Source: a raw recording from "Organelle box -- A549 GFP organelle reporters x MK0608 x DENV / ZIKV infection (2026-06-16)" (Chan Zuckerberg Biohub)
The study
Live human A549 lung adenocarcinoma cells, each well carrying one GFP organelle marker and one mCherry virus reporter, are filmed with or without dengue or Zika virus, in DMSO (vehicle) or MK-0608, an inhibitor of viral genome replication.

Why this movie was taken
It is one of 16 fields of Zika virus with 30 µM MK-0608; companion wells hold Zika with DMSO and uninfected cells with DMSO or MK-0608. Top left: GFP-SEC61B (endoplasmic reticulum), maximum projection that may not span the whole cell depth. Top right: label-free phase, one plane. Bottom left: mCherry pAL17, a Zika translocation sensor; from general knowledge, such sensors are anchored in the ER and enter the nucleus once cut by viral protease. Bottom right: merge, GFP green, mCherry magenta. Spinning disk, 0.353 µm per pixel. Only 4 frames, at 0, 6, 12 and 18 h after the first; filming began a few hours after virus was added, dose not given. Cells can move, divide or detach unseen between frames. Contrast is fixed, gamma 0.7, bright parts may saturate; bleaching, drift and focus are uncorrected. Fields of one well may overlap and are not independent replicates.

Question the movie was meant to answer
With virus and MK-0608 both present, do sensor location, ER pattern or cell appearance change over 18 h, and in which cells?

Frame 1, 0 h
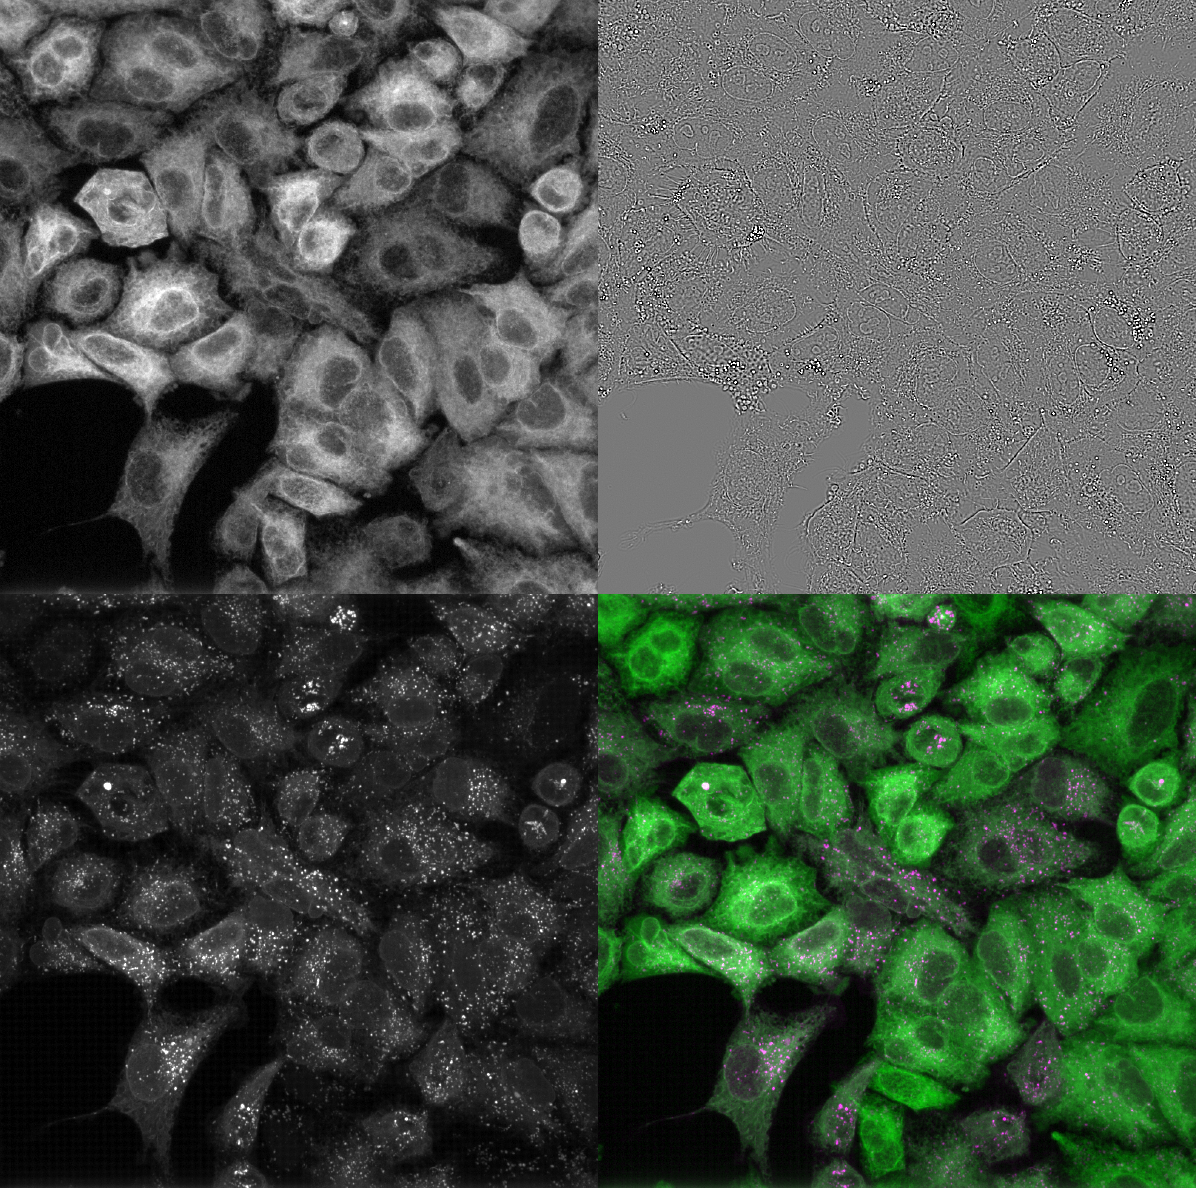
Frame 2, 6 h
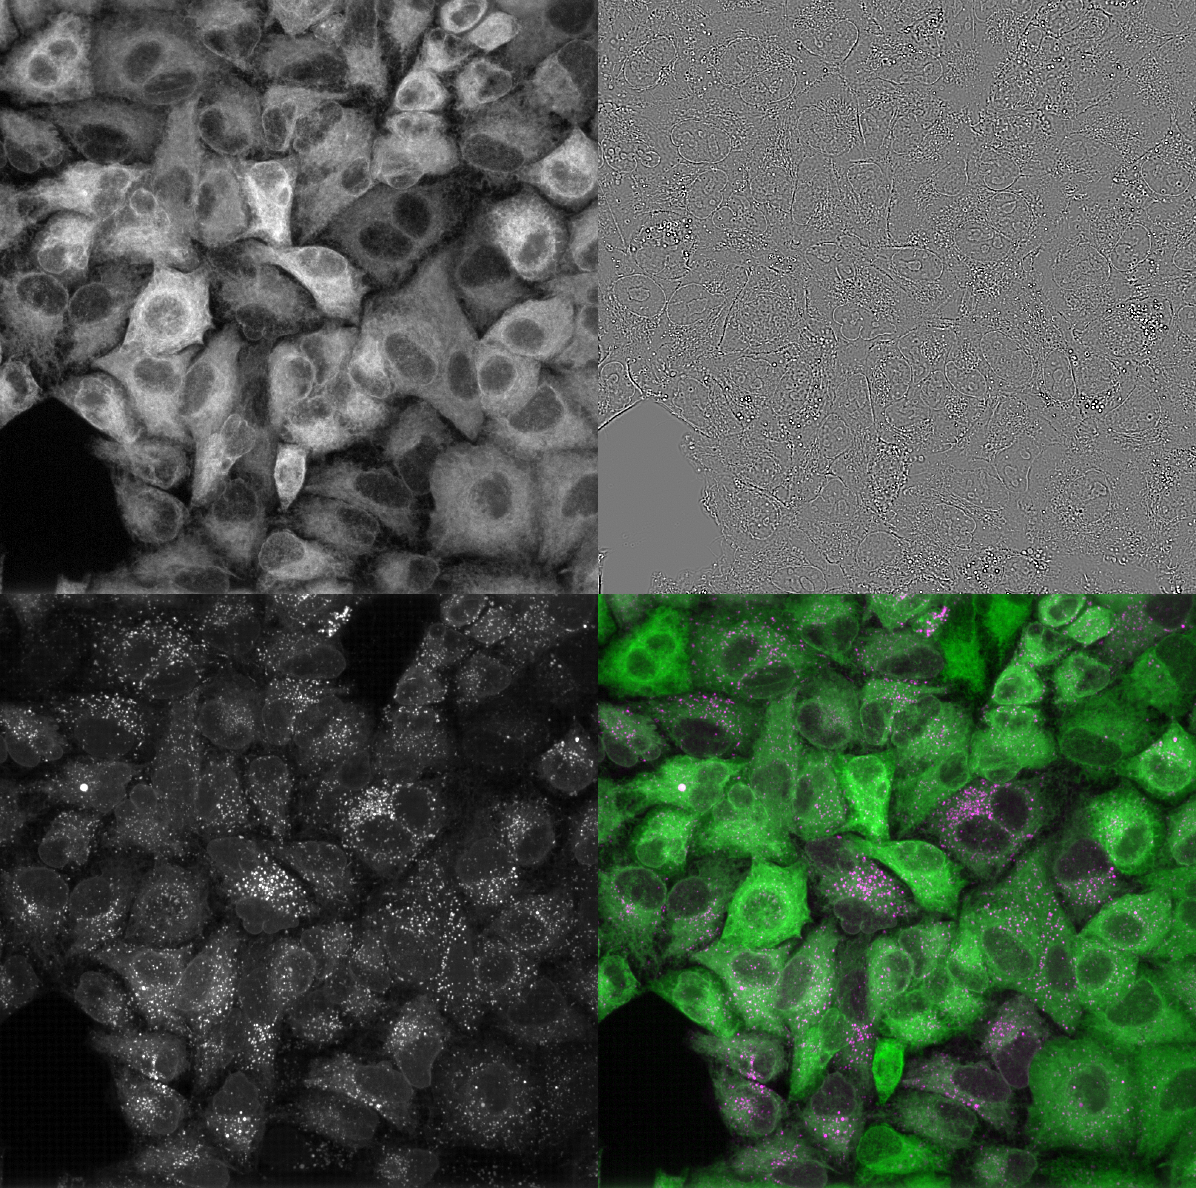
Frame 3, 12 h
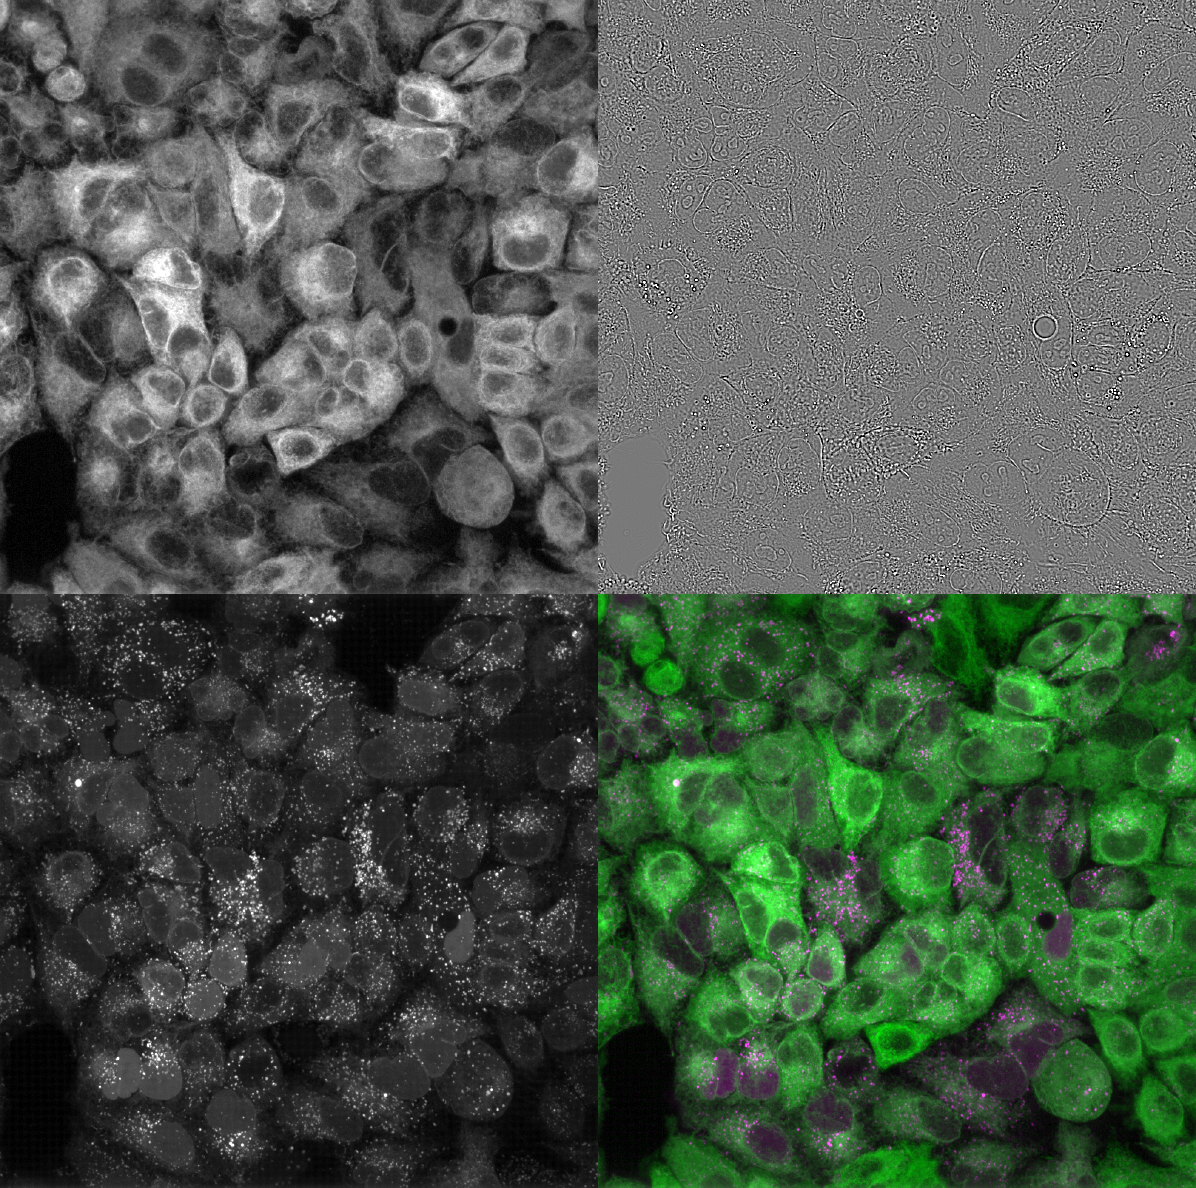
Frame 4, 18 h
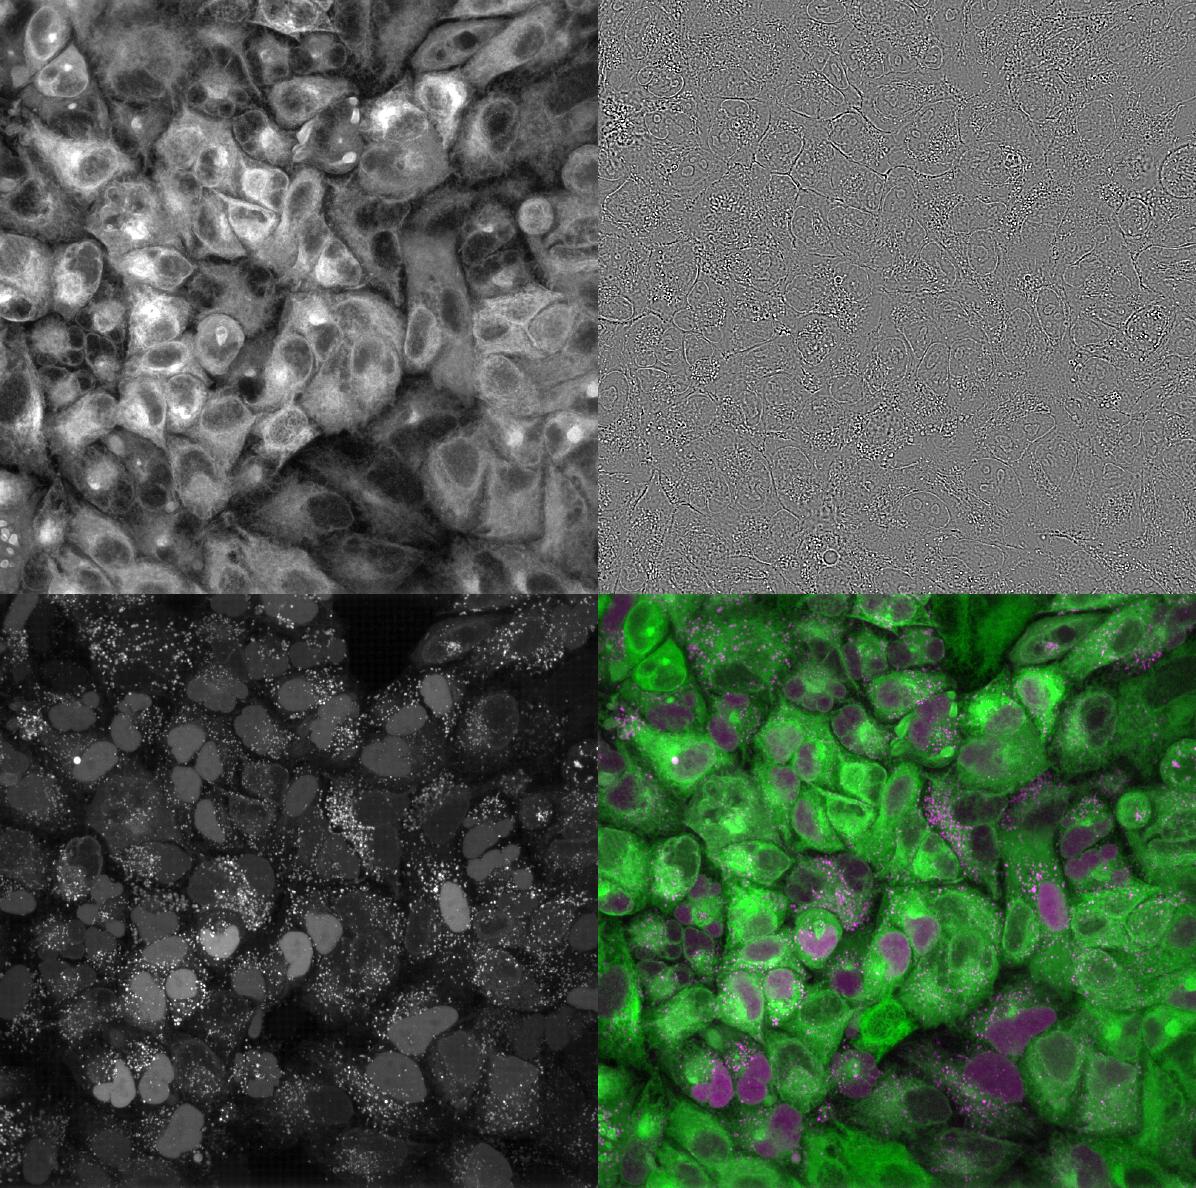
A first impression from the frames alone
Nuclei are indented around dense juxtanuclear SEC61B patches. Frames: SEC61B begins to gather beside a few nuclei at 12 h. By 18 h bright compact patches sit in concave nuclear bays, several in sensor-positive cells. Established: Zika collects ER into perinuclear replication compartments. Inference: the packed membrane, or the cytoskeleton that gathers it, deforms the nucleus. Alternatively the ER simply collects in a bay that was already there, because uninfected A549 cells also have lobed nuclei. The patches persist under a polymerase inhibitor, so they may track viral protein load more than RNA copying.

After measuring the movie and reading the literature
Zika ER clumps rarely sit in nuclear dents
In four Zika-infected fields the endoplasmic reticulum gathers into bright compact clumps beside nuclei, but at 18 h only 6 of 69 measurable nuclei touching a clump were dented at that spot, and whether clumps cause dents is untested.

Zika virus is known to gather the endoplasmic reticulum into a dense compartment beside the nucleus. The first reader saw SEC61B patches in a well given the replication inhibitor MK-0608 and proposed that nuclei are indented around them.

The decisive tests come first. Which appears first, patch or bay, cannot be settled with frames 6 h apart and no nuclear marker. The test that could be run came out mostly against general indentation: of 69 sensor-filled nuclei touching a patch at 18 h, 6 were concave there, 1 of 21 in the main movie. Patch overlap with bays was at chance in the main movie and not significant in any field. Nuclei with patches were no less convex than those without, and a second segmentation found infected nuclei not consistently more lobed; the lowest value was uninfected.

Other measurements lean toward the claim. Outlines facing a patch were flatter than chance over the four fields (mean rank 0.367, chance 0.5), carried by one treated field (D4_8) and the untreated field. A poorer mask gave above-chance mean overlap in all four fields, although only 42 of 86 nuclei exceeded chance. Concavity at the ER peak reached 24% of 25 nuclei in the untreated field at 18 h, some of them probably dying. My masks miss horseshoe nuclei and narrow notches, so 6 of 69 is an under-count. Maximum projection can also make ER above or below a nucleus look seated in a bay.

The patches themselves are real in 4 of 4 infected fields. In the main movie counts go from 18-22 to 48 at 18 h; the other two treated fields end at 44 and 45, the one untreated Zika field at 68 with a rise already at 6 h; uninfected fields end at 20 and 7, without dense bodies by eye. Later onset under drug is therefore seen, but with one well per condition and one untreated field it is not a measured drug effect.

Order is mixed: a lobed D4_15 cell had its juxtanuclear zone between its lobes before ER condensed, while one C4_10 nucleus seems to deepen its bay after. Uninfected A549 also have lobed nuclei with ER in the bay. I infer, without having imaged the centrosome, that the compartment assembles on the existing juxtanuclear side and only sometimes adds deformation.

The nearest paper opened places the Zika compartment at the microtubule-organising centre in A549 cells; another describes the same dense ER body live. Neither passage set mentions indentation. Whether patches follow viral protein or RNA is untested here; flavivirus proteins alone can remodel ER. The dataset record is silent. The patches are ordinary; local indentation in a minority of cells remains possible and unproven.

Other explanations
1) Packed ER or its cytoskeleton indents the nucleus (about 20%): for, D4_8 and C4_10 curvature, C4_10 deepening in one nucleus, means above chance with the poorer mask; against, 6 of 69 concave, no solidity difference, no effect in D4_15 or main movie. 2) Chance or selection of striking cells (about 10%): for, main movie at chance; against, pooled rank 0.367 and D4_8. 3) Projection: GFP is a maximum projection that may not span the cell, so ER above or below a nucleus can look as if it lies beside or inside a bay, and overlapping lobes or neighbours can fake a bay; this cannot create the infected-only bright patches under the same display but could create some of the apparent bays (not separable here). 4) Focus, contrast or saturation: unlikely for patches (<5%); sharpness does not rise. 5) Dying, fragmenting cells in C4_10 at 18 h probably inflate concavity. 6) Drug effect on ER: no compact patches in the one drug-only field. 7) Viral protein load rather than RNA copying: untested; neither was measured, and incomplete inhibition fits equally.

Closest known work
Nearest: PMC13288479 (opened, passages): Zika and West Nile replication vesicles cluster on one side of the nucleus at the MTOC in A549 cells; same line and location; differs in using fixed stains, and the passages returned do not mention indentation. PMC10754076 (opened, passages): Zika concentrates ER into large bright perinuclear main replication compartments with dsRNA and NS proteins, live and STED; same structure, other ER reporter. PMC13517270 (opened, passages): Zika compartment is a toroidal ER structure adjacent to the nucleus and NS3 alone makes a similar one. PMC6714791 (opened, passages): tick-borne encephalitis NS proteins remodel ER without RNA replication. PMC10766649 (opened, keyword passages), PMC5915449 (opened, keyword passages), PMC7381349 (opened, no keyword match): nothing on nuclear indentation found. Not opened, abstract opening only: PMC7708840 (Zika dense central ER), PMC9640912 (live dengue ER reporter), PMC3447744 (kidney-shaped nucleus around a cytomegalovirus assembly compartment). Left as possibly new: only live timing under MK-0608 and the unproven local nuclear flattening.

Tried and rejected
First patch counter (ratio to local median) was driven by sheet gaps. First mCherry masks captured puncta clusters, not nuclei. Second masks had merges and splits; their above-chance means are reported but given less weight. A random-forest mask failed visibly in uninfected cells and was not used. The GFP component-tree mask covers 11-39 nuclei per frame and misses strongly lobed ones. No blinded hand count of bays was done; uninfected zooms were read unblinded. Bay-versus-patch order was looked at only in six hand-picked regions at 6 h spacing. No pooled p value was computed for the 69 nuclei.

